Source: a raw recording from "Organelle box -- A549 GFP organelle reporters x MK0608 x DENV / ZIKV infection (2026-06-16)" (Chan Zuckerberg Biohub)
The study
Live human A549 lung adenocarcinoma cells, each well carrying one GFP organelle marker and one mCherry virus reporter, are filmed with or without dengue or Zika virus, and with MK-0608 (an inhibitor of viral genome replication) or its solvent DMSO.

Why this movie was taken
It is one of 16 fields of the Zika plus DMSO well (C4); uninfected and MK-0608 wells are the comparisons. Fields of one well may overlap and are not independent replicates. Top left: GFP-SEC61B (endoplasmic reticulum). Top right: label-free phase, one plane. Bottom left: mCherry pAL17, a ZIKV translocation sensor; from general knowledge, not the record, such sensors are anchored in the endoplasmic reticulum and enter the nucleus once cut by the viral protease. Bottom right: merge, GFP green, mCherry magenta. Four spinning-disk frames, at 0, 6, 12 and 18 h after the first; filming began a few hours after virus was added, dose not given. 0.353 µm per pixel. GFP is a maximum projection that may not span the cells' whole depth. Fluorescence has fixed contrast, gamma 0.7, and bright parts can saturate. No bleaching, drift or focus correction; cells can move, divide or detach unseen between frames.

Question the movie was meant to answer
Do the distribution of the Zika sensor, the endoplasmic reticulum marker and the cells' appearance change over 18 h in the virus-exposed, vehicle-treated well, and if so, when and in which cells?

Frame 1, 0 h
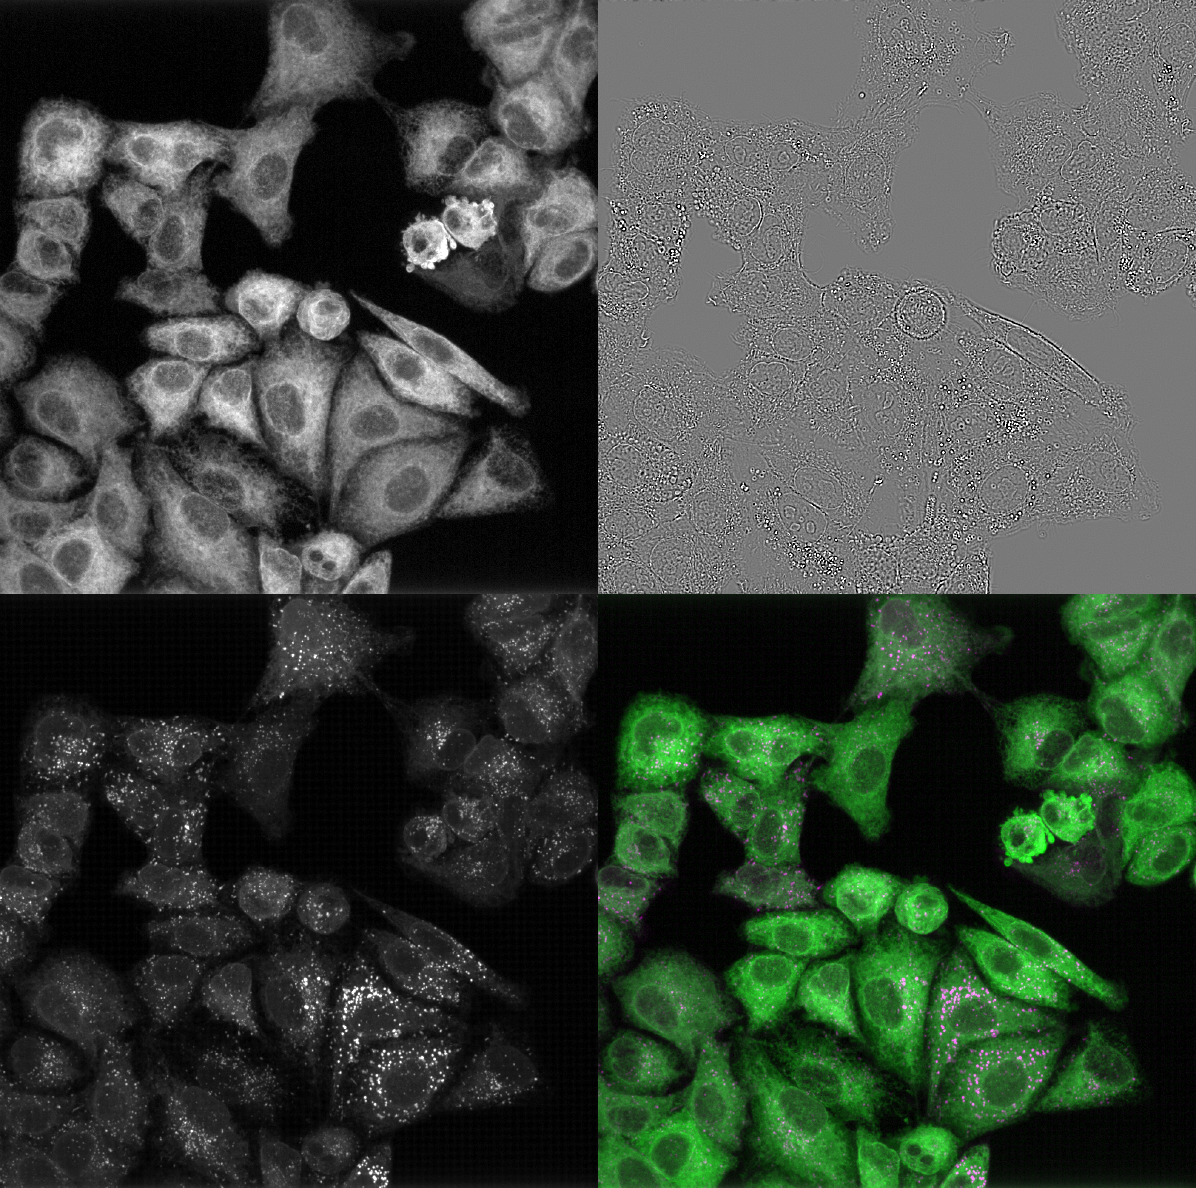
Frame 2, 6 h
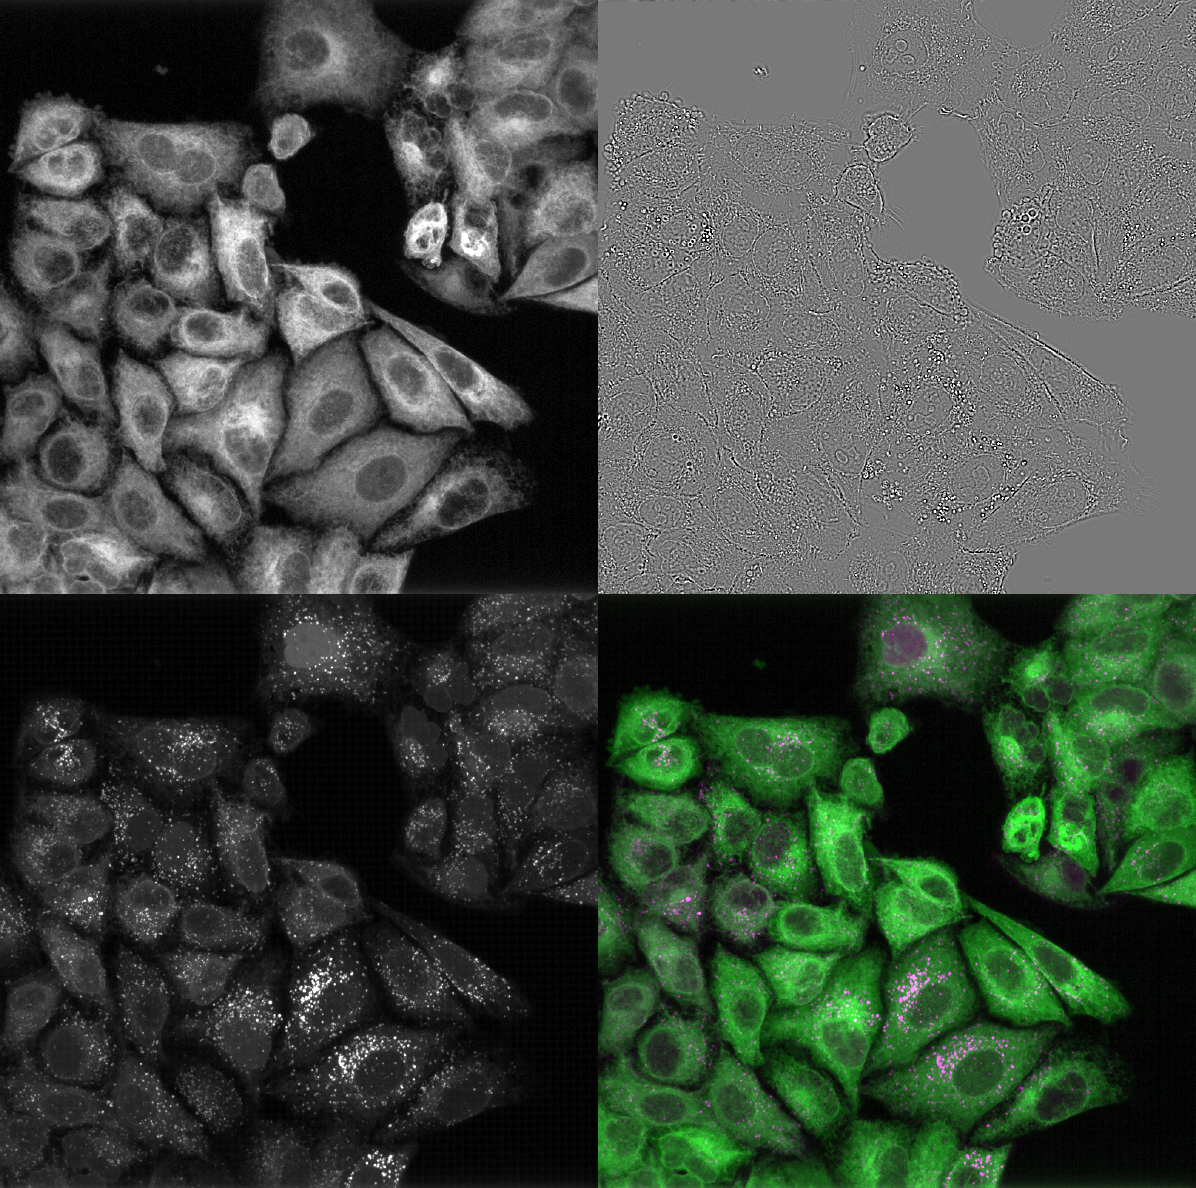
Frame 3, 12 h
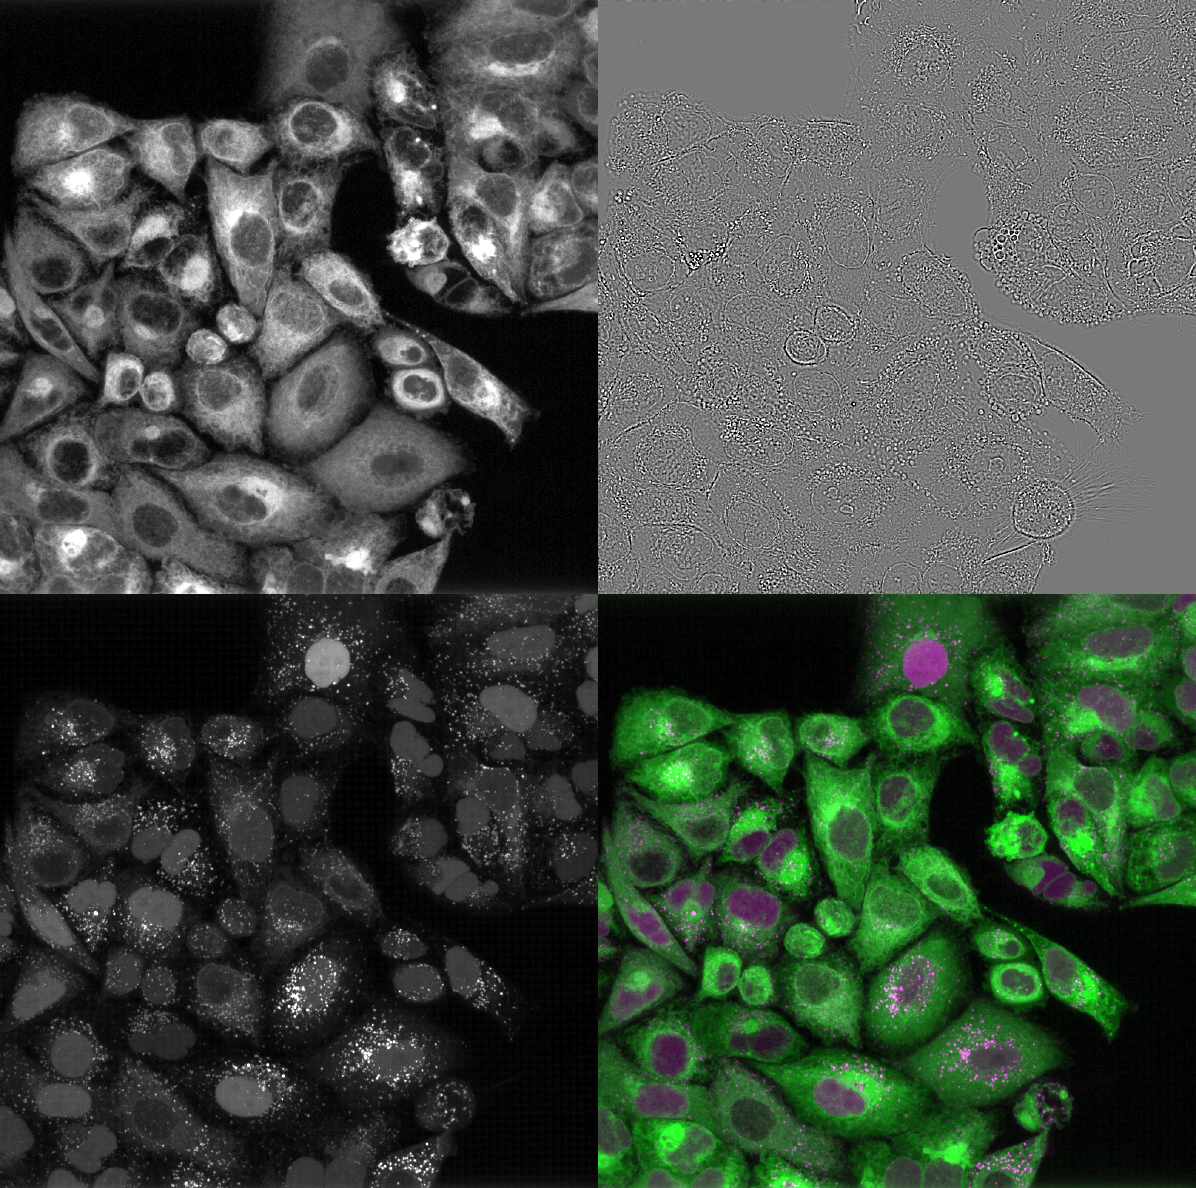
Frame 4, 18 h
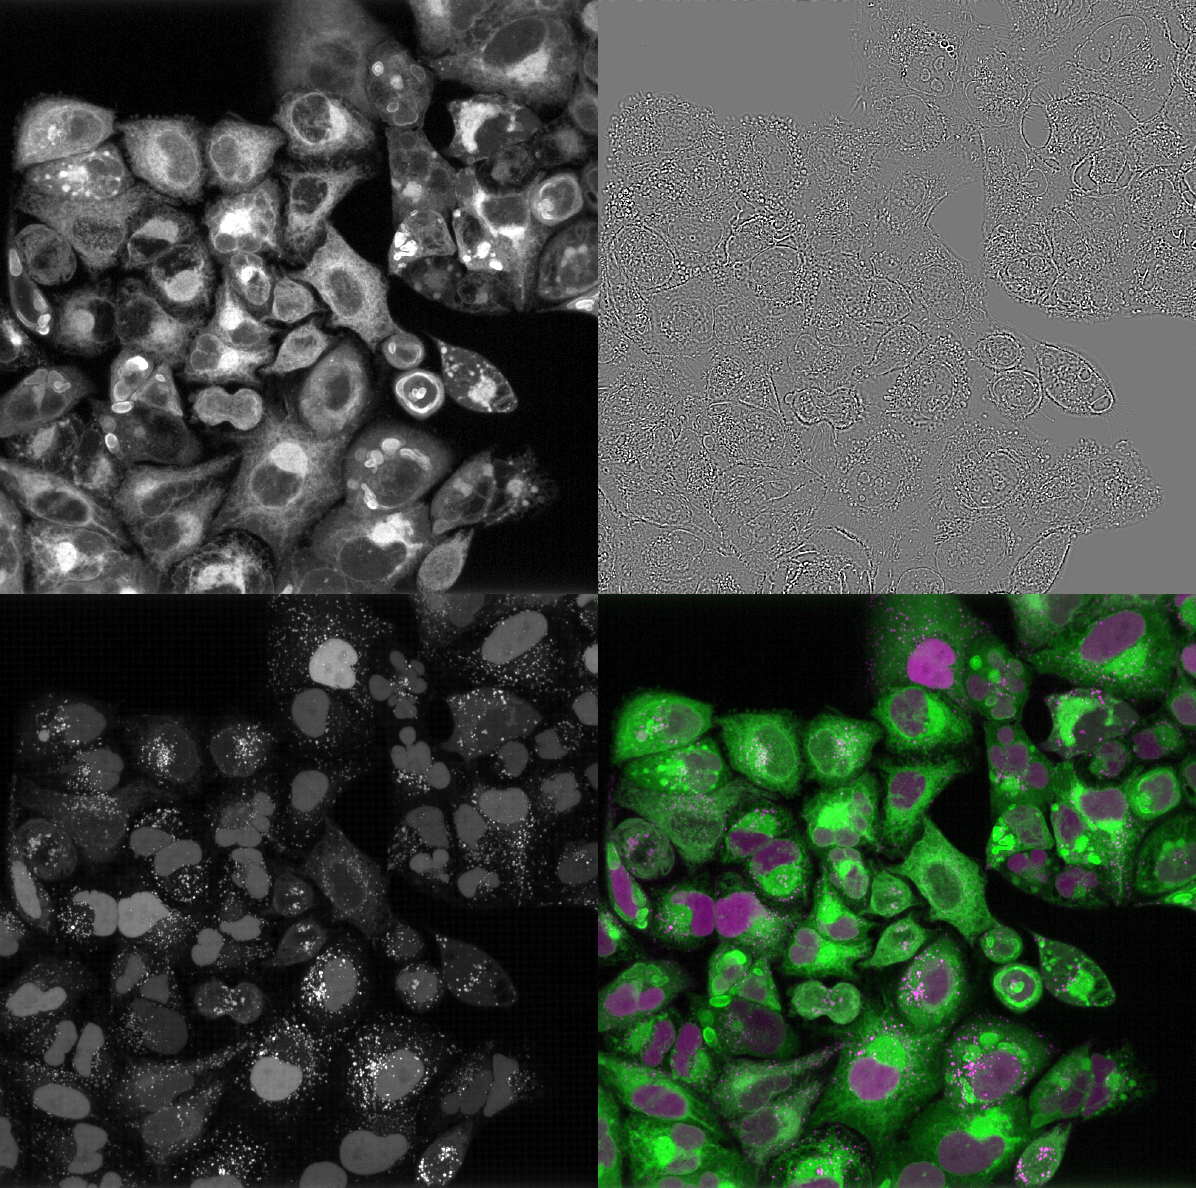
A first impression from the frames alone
A single juxtanuclear ER mass appears to be replaced by many scattered bright globules within 6 h. The frames show one dense ER mass in the upper-left cell at 12 h, and a cell with many separate bright ER globules at the same place at 18 h. The spindle-shaped cell also goes from juxtanuclear ER thickening to globules, while its nuclear sensor disperses. Published work on other Zika-infected cells describes ER clusters merging into perinuclear compartments, which is the opposite direction. My inference is that masses can break up late, either through mitosis, through a second remodelling stage, or through maturation of the membrane into compact whorls. Six-hour gaps leave cell identity as likely but not proven.

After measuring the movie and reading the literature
Bright ER globules join Zika-condensed ER mass
In a few Zika-exposed lung cells, the single dense clump of endoplasmic reticulum beside the nucleus is accompanied six hours later by several separate bright globules, mostly without sign of division, but four frames cannot tell whether the clump broke up.

The tests that would settle break-up, frequent imaging and markers for chromatin, NS3, dsRNA and ER lumen, cannot be run here. The control test available was weak: a blob count separates infected from control fields only at its strictest cut-off. Absence in controls therefore rests on looking at one uninfected and one MK-0608 field. In the latter, masses are only starting at 18 h, so it cannot show dependence of the later step on replication.

The upper-left cell itself holds up. At 12 h its ER is gathered in one dense patch beside the nucleus; at 18 h, with the same neighbours and lobed nucleus, there is a smaller patch and about a dozen separate globules. The rise holds at all four cut-offs. 'Replaced' is too strong: a mass about 6.4 um across survives. Mitosis is unlikely because the cell stays single and its nucleus keeps its outline while gaining sensor. The spindle cell is a poor second example: its mass grows, and its sensor signal falls and spreads, which may mean damage.

By eye, eight cells in three fields go from a mass to a mass plus globules. Measurement confirms a clear gain in five: the two in this movie and three in C4_12. It does not clearly confirm #39, #57 or #50, and two of ten comparators gain globules too. This is a minority feature of one well with a blurred boundary.

Origin is open. In four of seven measured gainers the mass loses enough signal to have supplied the globules, including two unsaturated cells. In three the mass grows. But masses in comparators lose similar amounts without globules, so loss does not show splitting. Globules on the nuclear rim and at the periphery favour local condensation. I put local remodelling at 45%, fission at 25% and damage at 18%. The maximum projection and saturation at 12 h could distort mass sizes and hide globules, but would not readily create well-separated ones.

The nearest paper I opened filmed Zika ER clusters merging into a perinuclear compartment, with division rarely recorded (PMC10754076). Under thapsigargin, GFP-Sec61b first condenses and then whorls emerge there (PMC8026990), an ordinary precedent for the order seen. What remains new, within a limited search, is globules following a Zika-associated ER mass in a few cells; their cause is untested.

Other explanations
1. Fission or shedding from the mass, about 25%. For: four of seven gainers have mass loss sufficient to supply globules. Against: mass also loses signal without globules in comparators (#31 367 to 235, C3 #91 324 to 198, C3 #82 192 to 99), so loss is not evidence of splitting; mass grows in three gainers; published imaging rarely recorded division. 
2. Early damage or death with ER vesiculation, about 18%. For: spindle cell; smooth ER in #39 and #40 (texture 0.141 to 0.075, 0.121 to 0.079), although comparator #31 also falls (0.144 to 0.085). Against: main #5, #28 and #29 stay spread with sensor-filled nuclei. 
3. Mitosis, about 3% for the upper-left cell: it stays single with its nuclear outline. Not excluded for the spindle cell. 
4. Marker-driven aggregation (OSER) alone, about 4%: none seen by eye in one uninfected field with the same marker. 
5. Different cell, or projection/focus/saturation artefact, about 5%. The maximum projection could hide or merge globules in depth, bring globules over the mass, or change apparent mass area; 12 h saturation (286 px in the upper-left cell) shifts mass balance. It does not easily create well-separated globules, and the display is not averaged.

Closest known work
Nearest: PMC10754076 (opened). Live SIM of Zika-infected HeLa with an ER marker: clusters grow, merge and converge into perinuclear compartments, about 16-28 hpi; 'division event of RCs has been rarely recorded'. Same: Zika, dense perinuclear ER. Differs: cell line, marker, and globules precede the large mass there. Left as new: globules seen after a mass, in a few cells of one well. 
PMC8026990 (opened): GFP-Sec61b condenses, then whorls emerge under thapsigargin; NRK, no Zika. 
PMC9640912 (opened): dengue reporter with perinuclear ER increase; no globule stage in passages read. 
PMC8430881 (opened): plant OSER is dynamic and reversible. 
PMC13517270 (opened): Zika NS3 builds a compartment-like structure; no later break-up in passages read. 
PMC7708840 (not opened; abstract): dense tubular matrices in Zika cells.

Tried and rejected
Field-wide compact-blob count: at cut-off 0.16 and 18 h, C4 fields 76, 76, 67, 55 versus A4_5 35 and D4_12 35; at 0.08 there is no separation (81, 113, 83, 103 versus 111, 106). It also counts ordinary texture, so it does not establish specificity. Automatic mass counts flagged ordinary perinuclear ER in controls and gave no incidence. A stricter detector gave 96 candidates in four C4 fields; read by eye, unblinded, eight looked like mass plus globules and roughly 30-40 kept one mass; some are wrong cells, so no rate is claimed. My first reading that #39 and #57 showed globule gain failed when measured. Texture does not define the class. Zero drift from phase correlation is uninformative. Sensor mixing was tested and rejected. Sensor ratios in circles include puncta and neighbours; in main #5 this ratio falls (4.5 to 3.9), against the hand-box rise.

